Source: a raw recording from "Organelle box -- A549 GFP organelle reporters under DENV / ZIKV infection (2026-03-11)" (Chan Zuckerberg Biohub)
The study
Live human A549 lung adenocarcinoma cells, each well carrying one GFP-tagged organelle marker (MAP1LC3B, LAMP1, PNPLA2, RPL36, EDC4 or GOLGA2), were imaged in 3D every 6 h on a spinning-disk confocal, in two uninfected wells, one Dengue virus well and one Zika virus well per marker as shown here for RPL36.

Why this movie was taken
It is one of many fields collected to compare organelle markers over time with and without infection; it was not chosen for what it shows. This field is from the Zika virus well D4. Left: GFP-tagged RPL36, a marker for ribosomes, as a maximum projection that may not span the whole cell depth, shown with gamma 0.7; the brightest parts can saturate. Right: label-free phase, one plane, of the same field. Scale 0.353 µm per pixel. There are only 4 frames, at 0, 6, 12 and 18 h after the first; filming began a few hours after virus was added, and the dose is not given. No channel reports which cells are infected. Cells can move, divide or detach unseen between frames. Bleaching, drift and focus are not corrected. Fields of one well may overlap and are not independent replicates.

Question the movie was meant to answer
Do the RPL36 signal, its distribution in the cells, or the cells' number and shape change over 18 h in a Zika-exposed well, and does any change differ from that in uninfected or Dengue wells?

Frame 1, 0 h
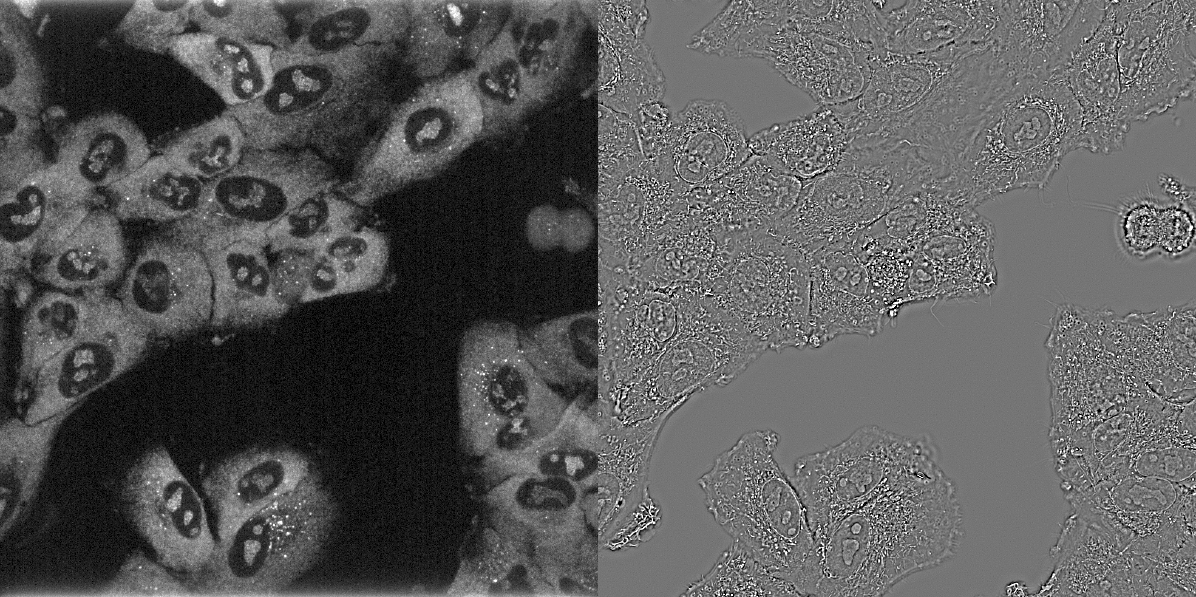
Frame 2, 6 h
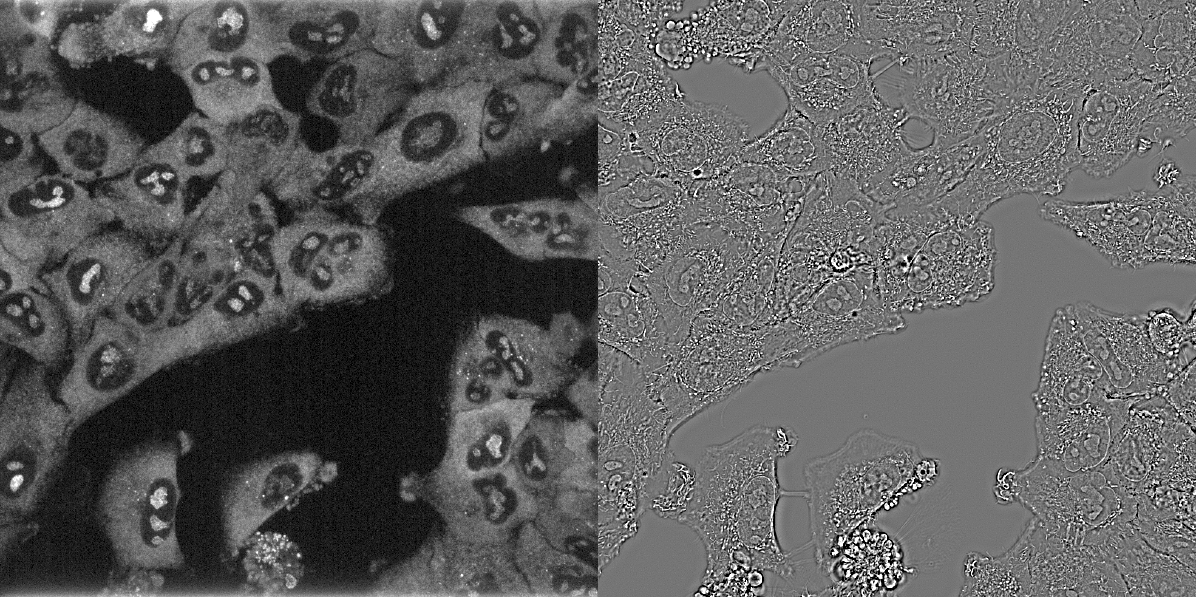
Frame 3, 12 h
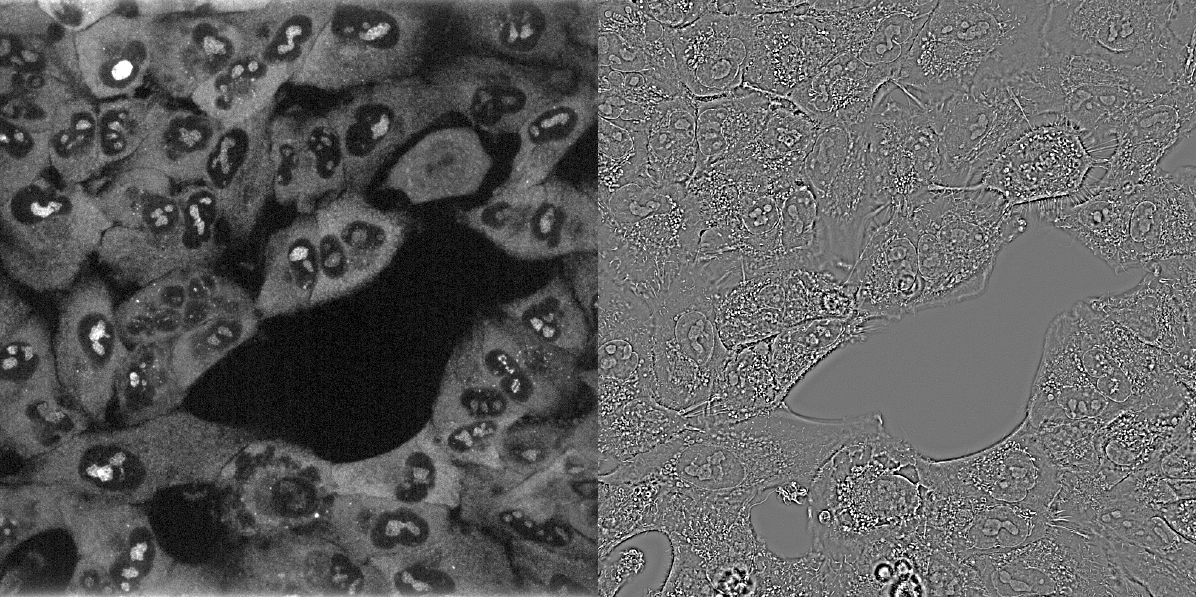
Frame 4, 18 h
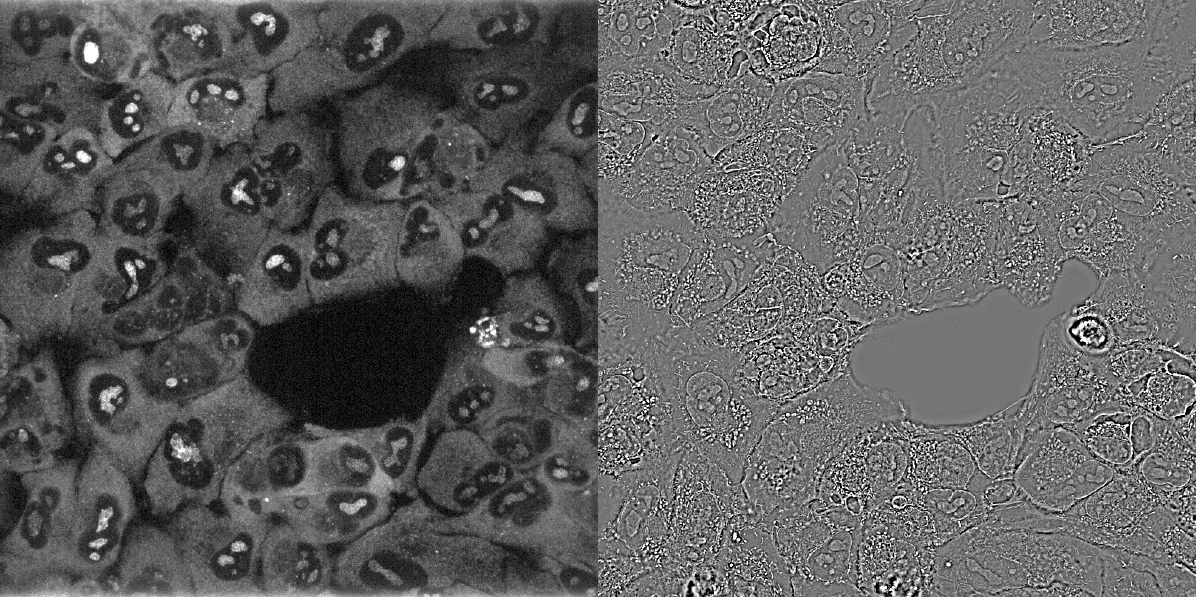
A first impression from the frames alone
Rounded RPL36-poor zones form beside the nucleus and indent it. Seen: by 18 h several cells hold a rounded zone pressed on the nucleus. It is dimmer in RPL36 than the surrounding cytoplasm but less dark than nucleoplasm, and phase often shows granules there. A few cells hint at this at 12 h. The notes count clear zones in 7 of 20 nuclei here and in none of 54 from uninfected and Dengue fields. Known: Zika remodels ER into juxtanuclear replication compartments. Inference: the zones are probably viral factories whose packed membranes displace most ribosomes. That would be notable because the genome must be translated by ribosomes close by, so translation may sit at the rim and replication inside. A swollen Golgi or a lysosome cluster could look the same.

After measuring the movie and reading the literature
Ribosome-poor discs beside nuclei in a Zika well
In one Zika-exposed well, 11 of 47 sampled cell views at 18 h showed a rounded patch beside a nucleus with less ribosome marker than the surrounding cytoplasm, against 1 of 62 in uninfected and Dengue wells; this fits the known Zika virus factory, but no viral marker was present to prove it.

No movie here carries a viral, ER, Golgi or lysosome marker, so the identity of the zones cannot be tested; only their presence, shape, timing and distribution among wells can.

The zones are there. At 18 h several cells in the Zika field carry a rounded patch against the nucleus, greyer than cytoplasm but brighter than nucleoplasm, and so do cells in a second Zika field. In some of them phase, a single plane, shows a bounded disc with coarse granules near its edge.

In shuffled crops from three Zika, two uninfected and one Dengue field, clear zones appeared in 11 of 47 Zika crops and 1 of 62 controls. Phase alone gave 10 of 47 against 0 of 62, with six crops clear in both channels. In Zika fields clear zones were 0 of 67 at 0 and 6 h and 2 of 31 at 12 h. Against this, all Zika fields come from one well, I had seen the frames beforehand, and more Zika than control crops were excluded as non-nuclear (25 against 10 of 72). Faint dim patches are common everywhere: counting them, 14 of 47 and 14 of 62, no difference remains. Control patches are as dim as Zika zones and several as large. The specific feature is therefore the smooth, rounded shape, which rests on my visual scoring.

The projection matters. It can merge overlapping cells, which may explain some crowded cases in the main field, and it adds signal from above and below a disc, so the residual signal of about 70% (15 picked zones) is not a true interior level. It is less likely to create the discs, since single-plane phase shows them too.

The best explanation is the Zika replication compartment, about 75% likely. Published compartments lie beside the nucleus, cover 50-300 µm² and rise from 16 h after infection; the discs measure about 70-140 µm² and come late. Electron tomography reports ribosomes generally missing inside Zika factories and mitochondria around them. That is the nearest known result; only the live view with a ribosomal protein and phase is left as new. A reorganised Golgi region is the main rival, and a well effect cannot be excluded.

Two parts of the original reading are unsupported. Indented and lobed nuclei are common in controls and at 0 h, and I did not count them. Translation at the rim with replication inside was not tested and cannot be in a projection. No paper accompanies the data.

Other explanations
1. Expanded or scattered Golgi, or centrosomal cytoplasm: about 0.1. For: 13 of 62 control crops have possible dim patches, as dark as the Zika zones. Against: clear, smooth-edged discs are 11/47 vs 1/62; published Zika EM finds the Golgi barely visible.
2. Well-to-well difference unrelated to virus: about 0.07. Only one Zika well exists for this marker; cannot be excluded.
3. A nucleus or cell above or below, joined by the projection: about 0.05 overall, and likely for some crowded cells in main (crop 40). Against: discs also in the less crowded ZIKV_3, and 10/47 vs 0/62 bounded discs in single-plane phase.
4. Lysosome or autophagic cluster, or swollen vacuole: about 0.03. Against: true vacuoles here are near black with smooth walls, while zones keep intermediate signal. Not tested with LAMP1.
5. Crowding alone: unlikely. Empty area at 18 h is 9-17% in Zika and 14-27% in control fields, but DENV_2 (14%) had 1/20 and ZIKV_3 (17%) 4/16.
6. Scorer bias: reduced by shuffling, not removed, as I had seen the frames.
7. Display, noise or bleaching: unlikely, see a check and the phase channel.

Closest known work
Nearest: PMC8435300 (opened passages): EM tomography of Zika-infected glioblastoma cells. Same: very large cytoplasmic factories, mitochondria around but not inside, ribosomes occasional but generally missing, Golgi barely visible. Differs: fixed EM, other cells. Left as new: only the view in living A549 cells with a tagged ribosomal protein and phase.
PMC10754076 (opened passages): live ER imaging; Zika main perinuclear compartments 50-300 µm², rising from 16 h, also in Dengue. Same: place, size range, late onset. Differs: ER and viral markers; the passages returned, though searched for ribosomes, mention none.
PMC13517270 (opened passages): Zika compartment is a toroidal ER structure adjacent to the nucleus. Differs: no ribosome imaging in the passages read.
PMC7708840 (abstract only): Zika-induced dense tubular ER matrix in the central ER.
PMC11496782 (abstract only): label-free phase imaging of changes after virus infection.
PMC7229856 (abstract only): polymerase NS5 suppresses viral translation to clear the template of ribosomes.

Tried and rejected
Automatic nuclear segmentation missed nuclei and caught gaps between cells, so it was dropped; nucleolus-seeded crops were used, with false seeds removed by eye before unblinding. RPL36 depth and zone area failed as discriminators: faint control patches are as dim and several are as large. Phase texture inside a zone versus a ring gave no consistent difference. A loose definition of zone removes the well difference. Nuclear indentation was not measured. A further decoded folder (other3) that I had not opened was summarised for intensity in a check but used in no count.

